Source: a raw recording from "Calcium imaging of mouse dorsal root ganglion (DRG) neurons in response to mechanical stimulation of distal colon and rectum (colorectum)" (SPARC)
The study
The authors study how colorectal sensory neurons respond to mechanical stimulation and to osmotic and inflammatory chemicals, and where these neurons lie in thoracolumbar and lumbosacral DRG. Ganglia are imaged live ex vivo, still connected to the colorectum, in 32–34°C Krebs solution.

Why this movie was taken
It is one of many recordings made across animals, ganglia and stimuli, not chosen for what it shows. It films the L1 DRG of a 16-week female mouse, zymosan group (treatment details not given). VGLUT2 sensory neurons express GCaMP6f (brighter when calcium rises). Only a small share of a ganglion's neurons serve the colon. The stimulus, inferred from the file name, is probably graded colorectal distension (15 to 60 mmHg); onset times are not recorded. Top: widefield fluorescence, reduced in size. Bottom: same field aligned, each spot's rise over baseline relative to its surroundings (black none, white 4%), lightly smoothed in space and time. It hides field-wide changes; movement, focus shifts or debris can light it up, and rings or crescents on tissue shifts are probably dust. 175 frames, one kept in 12, about 0.2 s apart, cover about 35 s (timing from this mouse's other recordings); brief events may be missed. Scale unknown.

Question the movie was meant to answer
Do any neurons in this ganglion change their calcium signal during the recording, and if so, where and when?

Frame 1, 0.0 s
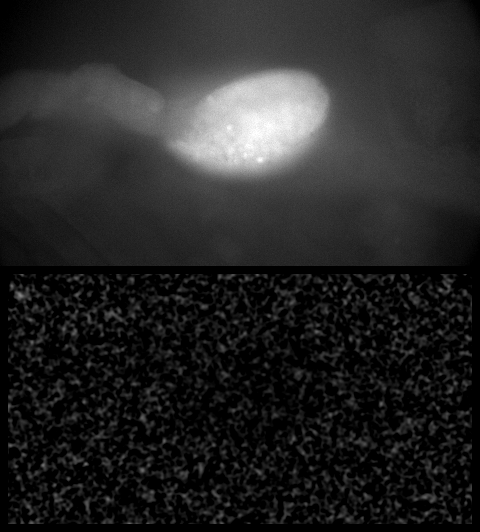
The L1 dorsal root ganglion houses the cell bodies of sensory neurons, each sending one axon branch to peripheral tissue and another toward the spinal cord. Here the ganglion is the bright oval, packed with GCaMP6f-expressing VGLUT2 neurons, and the dimmer cord beside its tapered end is probably its nerve or root. In colorectal afferents, stretch of the gut wall is known to open mechanosensitive channels in the endings. If the resulting spikes reach the soma, voltage-gated calcium channels open, and GCaMP6f should brighten quickly, then fade over seconds as calcium is cleared. Distension, if that is the stimulus, would therefore be expected to light a few scattered somata, since few L1 neurons serve the colon. Zymosan is used in other work to sensitise such afferents, but one recording cannot show that.

For now the ganglion looks quiet. A handful of small round somata near its lower margin already outshine their neighbours, yet the rise map shows only fine speckle there and no cell-sized spot. Their brightness is thus a starting level, which could reflect strong reporter expression, high resting calcium, perhaps from injury, or simply a position near focus. Most other neurons blur into a common glow, so weak responses from deep cells could be missed.

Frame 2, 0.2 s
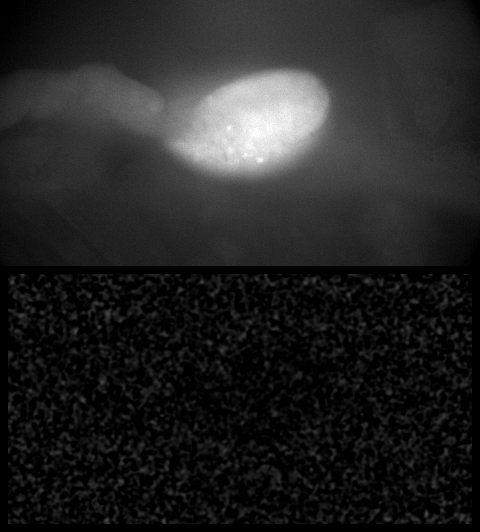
The L1 neurons stay at rest over this fifth of a second: no soma in the ganglion rises above its surroundings, and the bright cells near the lower margin hold the same places and much the same brightness. The rise map carries only fine speckle, spread as much over tissue outside the ganglion as over the neurons, and that speckle has grown fainter since the first frame, which reflects camera noise and smoothing rather than calcium leaving cells.

An interval this short is still informative for fast events, because in other neurons GCaMP6f brightens within tens to hundreds of milliseconds of a spike burst. A strongly firing soma near focus would probably have begun to show. So either the stimulus has not yet started, or it has not driven enough spikes into any visible soma; single spikes or deep cells could still escape notice.

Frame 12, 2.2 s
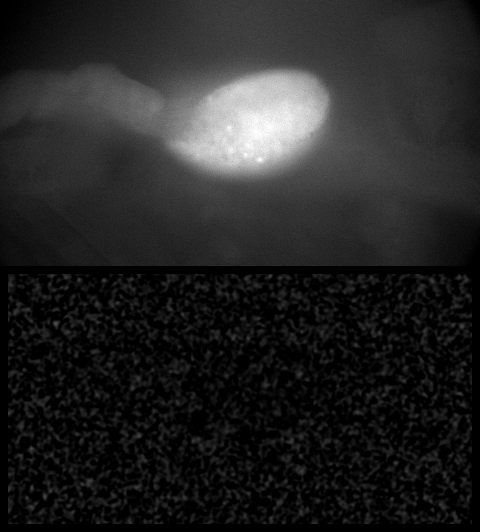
One small L1 neuron probably fires briefly in these two seconds. A compact spot in the broad half, toward the rounded end, stands above the speckle from 0.6 to 1.2 s, peaks near 0.9% at about 1.0 s and then fades. A few spikes opening calcium channels in the soma would produce this: in lumbosacral ganglia of the same reporter mice, GCaMP6f signals return to baseline within one to two seconds (PMC6513768). A second site, further in, begins to climb slowly from about 1.8 s. The rest of the ganglion stays quiet, and its speckle is fainter than over the dim tissue around it, so a rise of about 1% near focus can be seen while deep cells stay hidden in the glow.

The bright somata near the lower margin look unchanged, which fits steady reporter expression, focus or lastingly high calcium.

The ganglion does not shift at this time, so the early activity may be spontaneous. Sensitisation by zymosan could promote such firing, but this recording cannot show it.

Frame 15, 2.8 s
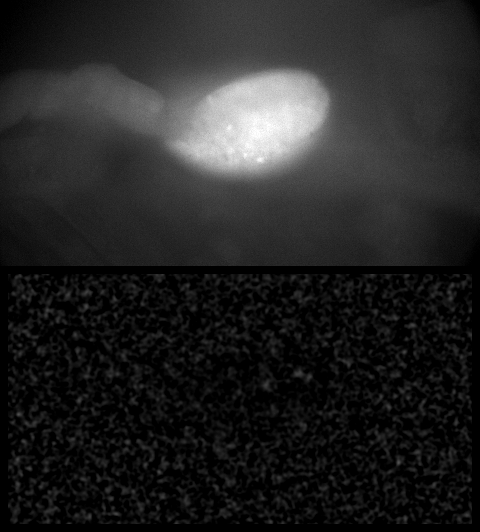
Two sites within the broad, rounded half of the ganglion now show calcium rises that probably come from three neurons. The outer site, which had already risen briefly near 1 s, jumps to about 1% between 2.0 and 2.4 s and holds. It is double: a second spot about a soma's width nearer the rounded end joins it by 2.4 to 2.6 s and is already weakening at 3.0 s. The inner site climbs more gradually, from about 1.6 s, and reaches 0.8% by 2.4 s. Brief spike bursts opening calcium channels would explain the fast rises, and slower repeated firing the gradual one. The signals are small, either because few spikes fired or because glow from surrounding neurons dilutes them.

Movement is a weak explanation: the ganglion holds still, and the sharp, bright somata near the lower margin show no rise. Other recordings of this ganglion show compact rises at these same places, several times larger at the first outer spot, which favours real cells. The staggered onsets give little support to one shared input, so spontaneous firing is as likely as a stimulus.

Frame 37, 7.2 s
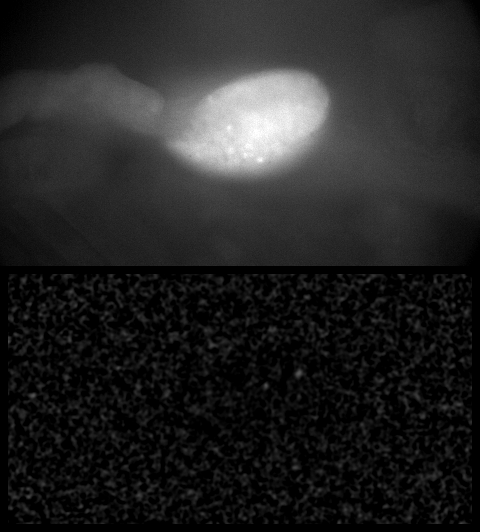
The neurons in the broad half of the ganglion stay weakly active, each on its own time course. The inner site reaches about 1.2% at 3.4 s, sinks to about 0.5% by 5.6 s and partly recovers at 6.4 s. The first outer spot stays raised almost throughout, dips near 5.5 s and peaks at 1.1% at 7.2 s. Its neighbour nearer the rounded end vanishes at 3.4 s and is back near 1% at 4.0 s. Repeated small spike bursts, with calcium entering, clearing over a second or so and entering again, would produce this.

These differences argue against tissue movement, which should move all the sites together. At about 6.3 s the whole ganglion does shift very slightly, at the moment when a matching shift appears in another distension recording of this ganglion. It probably marks the first distension step tugging the tissue. The three sites were active several seconds earlier, so distension did not start their firing, and no group of new somata is recruited in the first second after the shift.

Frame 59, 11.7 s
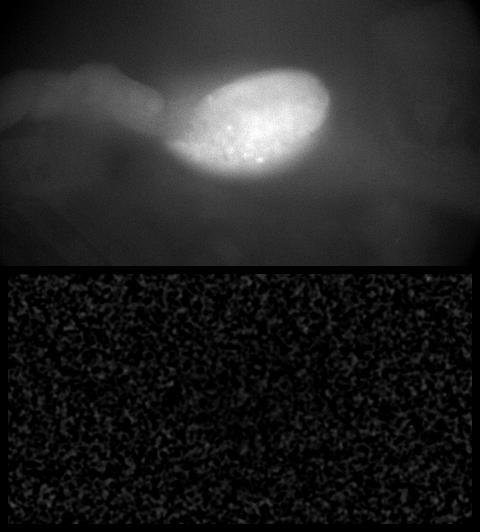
A new neuron fires about two seconds into what is probably the first distension step. A compact spot in the tapered half of the ganglion jumps to about 1% between 8.0 and 8.4 s, then falls to half and fades by about 10 s. This fast rise and slower decline is the shape expected of a spike burst followed by calcium clearance, which takes one to two seconds in comparable ganglia (PMC6513768). The outer spot nearer the rounded end rises almost together with it, to about 0.9% at 8.6 to 8.8 s. Its neighbour only flickers at 9.0 to 9.3 s and near 10.6 s, and the inner site fades.

The new spot is probably a real soma: in other recordings of this ganglion the same place rises to between 2.5 and 4%. The ganglion holds still between about 7 and 11 s, so movement does not explain the pair. Near-simultaneous firing of two cells could reflect the stretch, but other distension recordings of this ganglion do not show it firing at the same point of the step. By 11.7 s no soma stands out, and the bright somata near the lower margin remain steady.

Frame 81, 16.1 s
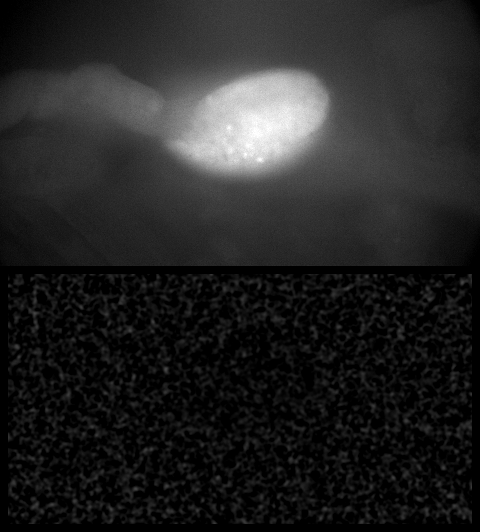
One neuron in the broad half of the L1 ganglion fires again, more persistently than before. The first outer spot climbs from about 13.1 s, reaches 1.1% by 13.7 s, holds near 1% for almost two seconds and is gone by 15.7 s. A plateau followed by a quick fall suggests repeated spikes keeping calcium topped up until firing stops. The rise sits at exactly the place that was active before. Its neighbour nearer the rounded end stays dark, while the inner site shows a weak, broad rise of about 0.5 to 0.6% from about 12 to 15 s.

The ganglion shifts slightly at about 12.9 s, again in step with another distension recording, which probably marks the second and stronger stretch. The neuron rises within about 0.4 s of it, as a stretch-driven afferent would. However, it was active before any shift, and neither other distension recording of this ganglion shows it rising at this step, so coincidence with spontaneous firing is as likely. Faint patches near the tapered end at 12.5 and 13.9 s do not persist. The bright somata stay steady, and no wider recruitment by distension is visible.

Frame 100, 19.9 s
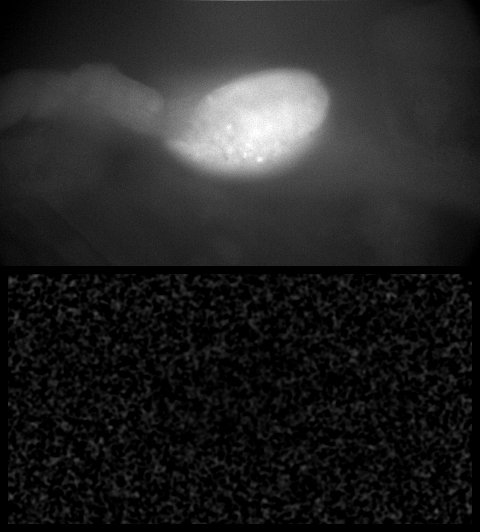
The L1 neurons stay near rest for these nearly four seconds: no soma holds a clear rise above the speckle, and only a faint flicker of about 0.5% returns at the first outer spot near 16.7 s. The strongest flicker lies mostly over tissue outside the ganglion, where dim light makes camera noise proportionally larger, so it says nothing about calcium. The outer neuron's last plateau therefore left no lasting change, as expected once calcium pumps and buffers have restored rest.

The ganglion slips back slightly at about 17.6 s, probably as the second distension step is released, and moves again, more clearly, at about 19.2 s as the third step probably begins. Neither movement lights a soma or a rim of tissue, a useful check that displacements of this size do not by themselves create compact spots. In the first 0.7 s of this stretch no visible neuron responds; its few colonic neurons may be slower, need stronger stretch or lie deep in the glow.

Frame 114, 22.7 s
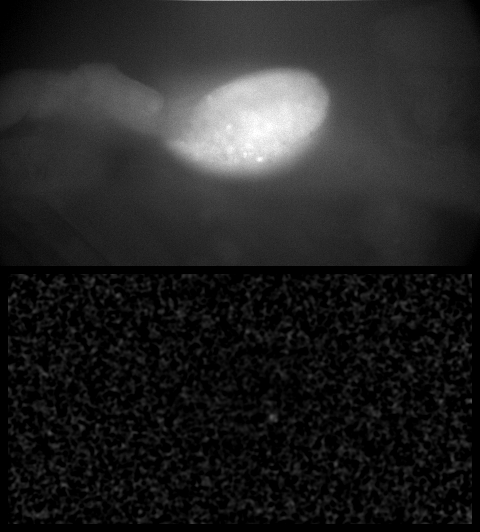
Two neurons become active during what is probably the third distension step. A new spot low in the broad half, beside the bright somata of the lower margin on their rounded-end side, rises to about 1% at 20.5 to 21.1 s, fades, returns by 22.1 s and reaches 1% again at 22.7 s. It lies several soma widths from the earlier inner site. Toward the rounded end, the outer spot that had fired near 8.7 s climbs from about 21 s to 0.9% at 21.7 s and stays weakly raised.

Short spike bursts would admit calcium twice in the low neuron. Its fade within about half a second is quick but not too quick for a soma: in comparable ganglia GCaMP6f resolves single spikes up to 4 Hz (PMC6513768). The shift of the ganglion came at 19.2 s, over a second before the first rise, and the sharp bright somata beside it do not brighten, so movement is unlikely. The stretch could have recruited these cells, with a delay of one to two seconds, but spontaneous bursts remain possible. Other somata stay quiet.

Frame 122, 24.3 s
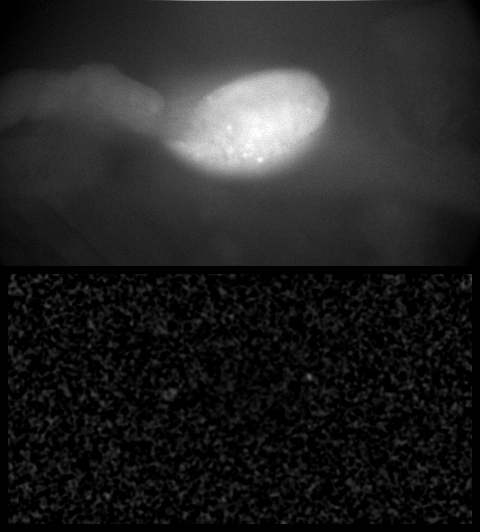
One neuron toward the rounded end of the L1 ganglion stays active, probably firing repeatedly at a low rate. Its spot, raised since about 21 s, stands near 0.9 to 1.0% from 23.1 s and reaches 1.2% at 24.1 s. It is the outer spot nearer the rounded end, which fired near 8.7 s, and not its neighbour about a soma's width away, which was active at 13 to 15 s and now only flickers, near 23.6 s. Calcium entry through voltage-gated channels is roughly balancing clearance.

The lower neuron, beside the bright somata, holds about 1% at 22.7 and 22.9 s and is lost by 23.3 s, so the two overlap only briefly. If the third distension step is still being held, as the steady displacement of the ganglion suggests, one cell keeps firing while the other stops, so they do not simply follow the stretch together. A hazy patch near the tapered end grows just as the ganglion slips back at 24.3 s, which makes movement its likely cause. No wider recruitment is visible.

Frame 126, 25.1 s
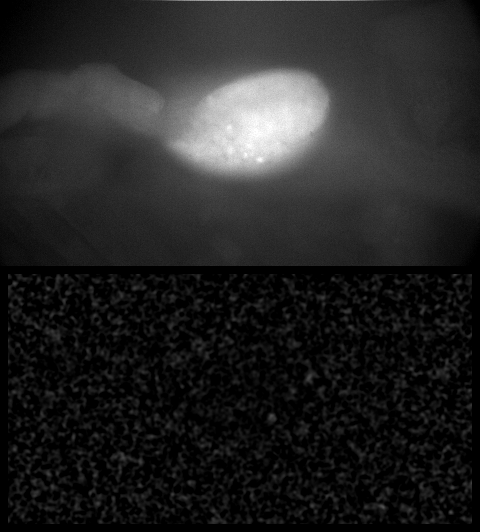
Two neurons in the broad half of the L1 ganglion are active just after what is probably the release of the third distension step. The outer spot dips from about 1.1% at 24.3 s to 0.6% at 24.7 s and recovers to 0.9% by 25.1 s. This partial dip fits calcium falling between two groups of spikes. The lower neuron, beside the bright somata, is silent until 24.7 s, then rises to about 0.9% by 25.1 s.

The ganglion slipped back to its resting place at about 24.3 s and is now still, so the return of the lower neuron 0.6 s later is not caused by that shift. Its rise without a fresh stretch points to spontaneous firing, or to a response as the bowel wall relaxes. The patch at the tapered end fades within half a second of the shift, as a displaced edge would. Two cells rising near the same moment could share an input, but no further somata join them.

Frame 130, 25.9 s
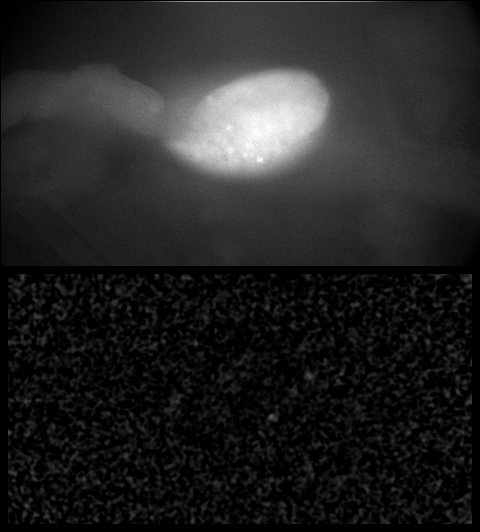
Two neurons in the broad half of the L1 ganglion stay raised together, both firing weakly and holding some calcium between spikes. The lower one, beside the bright somata, stands near 1% in every frame from 25.3 to 25.9 s; the outer one, nearer the rounded end, holds 0.8 to 1.0% over the same time. A broader, fainter haze of about 0.5% also lies between them in the broad half and could be a deeper cell blurred by overlying tissue.

This overlap might reflect a shared input, but the ganglion lies still at its resting place until 25.9 s, so no stretch is evident while they fire. Only then does the ganglion make its largest shift so far, probably the start of the fourth and strongest distension step, and the hazy patch appearing at the tapered end with it is probably displaced tissue. Because both neurons were already raised, neither that shift nor the stretch can have started their rise. No further somata are clearly recruited yet.

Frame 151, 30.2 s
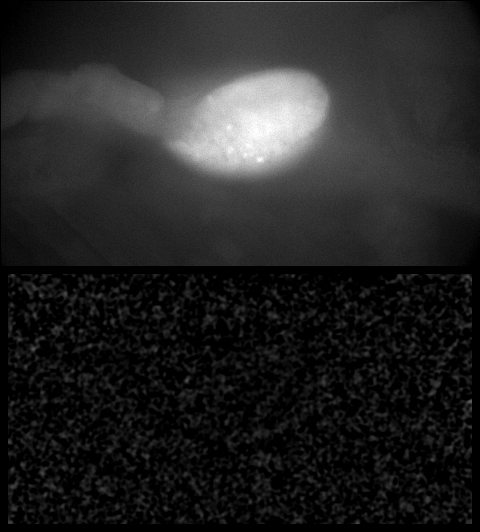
The ganglion is held displaced through these seconds, probably by the fourth and strongest distension step, and the lower neuron gives its strongest rise so far. It peaks at 1.4% at 26.1 s, dips and recovers to 0.9% near 27 s, is lost from 27.6 to 28.0 s, then climbs over 0.8 s to about 2.3% at 28.8 s and is gone by 29.6 s. A short, denser burst fits: GCaMP6f in comparable somata returns to baseline within one to two seconds (PMC6513768), and this spot shows similarly brief rises in another recording of the ganglion.

The neuron in the tapered half that fired at 8.4 s also rises again, to 1.1% at 26.3 s, about 0.4 s after the shift, and fades within a second. The outer neuron nearer the rounded end waxes and wanes at 0.5 to 1.0% until about 30 s. The lower neuron's peak comes three seconds after the shift, with the tissue steady, so movement does not explain it. Stretch may have driven these cells, but none fires throughout the step. The diffuse patch at the tapered end is more like displaced tissue.

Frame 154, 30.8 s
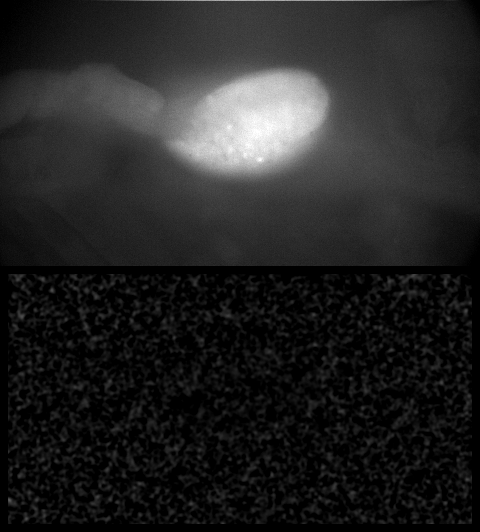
The L1 neurons are close to rest over these 0.6 s, as the displaced ganglion slips back near 30.7 s, probably on release of the fourth distension step. The lower neuron and the one in the tapered half show nothing, and only a trace, below about half a percent, lingers at the outer spot nearer the rounded end. The bright somata near the lower margin keep their places and look much the same.

The silence after the lower neuron's sharp peak at 28.8 s is what a brief burst predicts. In comparable ganglia GCaMP6f in the soma returns to baseline within one to two seconds (PMC6513768), so no tail should remain two seconds later. The slip-back, one of the largest displacements of the recording, lights no compact spot either, which is further evidence that the earlier spots were not made by movement.

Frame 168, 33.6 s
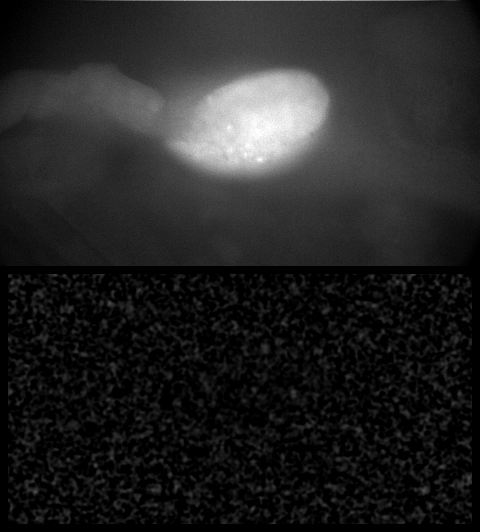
With the ganglion back at its resting place, several sources rise weakly, none of them strongly enough to name as a response. A hazy spot appears at about 32.0 s, reaches 0.8% at 32.2 s and lingers near half a percent. It lies in the broad half, more than a soma's width below both outer spots, where a faint haze was also present from 25 s, so it could be a deeper neuron blurred by overlying tissue. The outer spot nearer the rounded end gives a separate brief rise of about 0.7% at 33.0 to 33.2 s, as a spike or two would.

A second hazy patch near the ganglion's upper margin stands near half a percent from 33.2 s, and the lower neuron begins to rise at 33.6 s. The bright somata remain steady and the tissue holds still, so movement is not an obvious cause. If the last distension step ended near 30.7 s, this activity is spontaneous or an after-effect; no group of neurons is recruited.

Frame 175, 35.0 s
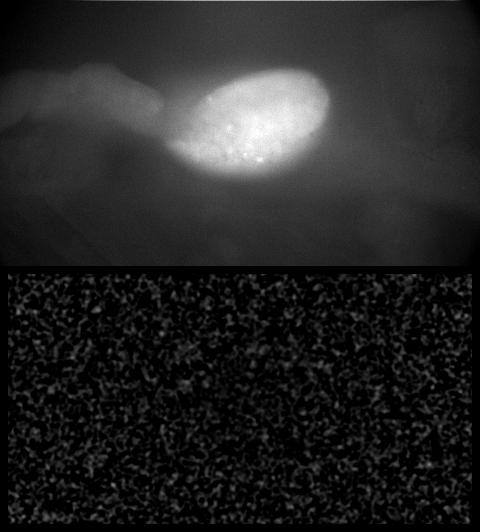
The recording ends with two more local rises while the ganglion lies still. The lower neuron rises to about 1.2% at 34.0 s and is down to 0.4% at 34.4 s, another brief burst at the same place as before. The patch near the upper margin builds to about 1% from 33.8 s and stays up to the end, so it is sustained where the lower neuron is brief. Its haze suggests a deeper soma, and the same place rises in another recording of this ganglion. Stronger noise in the last frame prevents judging whether it has ended.

Over 35 s at least five small sources rise and fall, most of them repeatedly and each on its own timing. The ganglion's own shifts suggest four distension steps of about five seconds, starting near 6.3, 12.9, 19.2 and 25.9 s. The lower neuron was most active in the last two but also fired after they ended, and others were active before the first. Sparse ongoing firing, perhaps boosted by strong stretch in a cell or two, fits better than a clear distension response.

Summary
The L1 ganglion holds sensory somata that receive spikes from endings in the periphery. Spikes open calcium channels in the soma, GCaMP6f brightens, and pumps and buffers restore rest within one to two seconds in comparable ganglia (PMC6513768). At least five small sources rise and fall here, mostly by about 1%. Two neighbouring outer cells lie toward the rounded end of the broad half. One is active near 1.0 s, from 2.4 to 7.4 s and at 13.1–15.5 s; the other, about a soma's width away, at 2.6–6.4 s, near 8.7 s and from 21 to about 30 s. An inner cell rises at 1.8–7.6 s and weakly at 12–15 s. A cell in the tapered half fires at 8.4 and 26.3 s. A lower cell beside the bright somata fires at 20.7, 22.1–22.9, 25.1–27.3, 28.8 (the strongest, about 2.3%) and 34.0 s. A hazy patch near the upper margin builds after 33.2 s.

The whole ganglion also shifts in four periods of about five seconds, starting near 6.3, 12.9, 19.2 and 25.9 s and larger in the last two. Similar sequences appear in other distension recordings, so these probably mark the pressure steps.

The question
Yes, some neurons probably change their calcium signal, though weakly. The sites stay fixed, rise at different times, and reappear in other recordings of this ganglion, in some reaching 2 to 4%; where the tissue lay slightly displaced, they moved with it. The largest shifts light no compact spots, so movement does not explain them. Whether distension drives them is less clear. The outer and inner cells were active before the first step. The lower cell is most active in the third and fourth steps, and the tapered-half cell rises 0.4 s after the fourth begins, but the lower cell also fires between and after steps, and the timing is not repeated in the other distension recordings. No cell fires throughout a step and no large group responds. Deep neurons, brief events, and decreases or ganglion-wide changes could have been missed.

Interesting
1. The same few cells fire in several recordings without being locked to the stretch. They may be spontaneously active, perhaps sensitised by zymosan. I am fairly confident that they are neurons, less so of the cause. Recordings without a stimulus, from untreated mice, and with spikes blocked by tetrodotoxin plus a blocker of resistant sodium channels would test this.

2. The lower cell's bursts grow during the two strongest probable steps, peaking at 28.8 s and gone by 29.6 s. It could be a high-threshold afferent with background firing. Confidence is low. Repeated steps with logged pressure and full-rate traces would show whether its firing follows pressure.

3. The somata near the lower margin stay bright, within about 1%, while weaker cells around them fire. They may express more GCaMP6f, hold high resting calcium after injury, or simply lie in focus. I am sure of the steadiness but not its cause. Depolarising them with potassium would show whether they can respond; calcium-lifetime imaging and ATF3 staining would separate the causes.

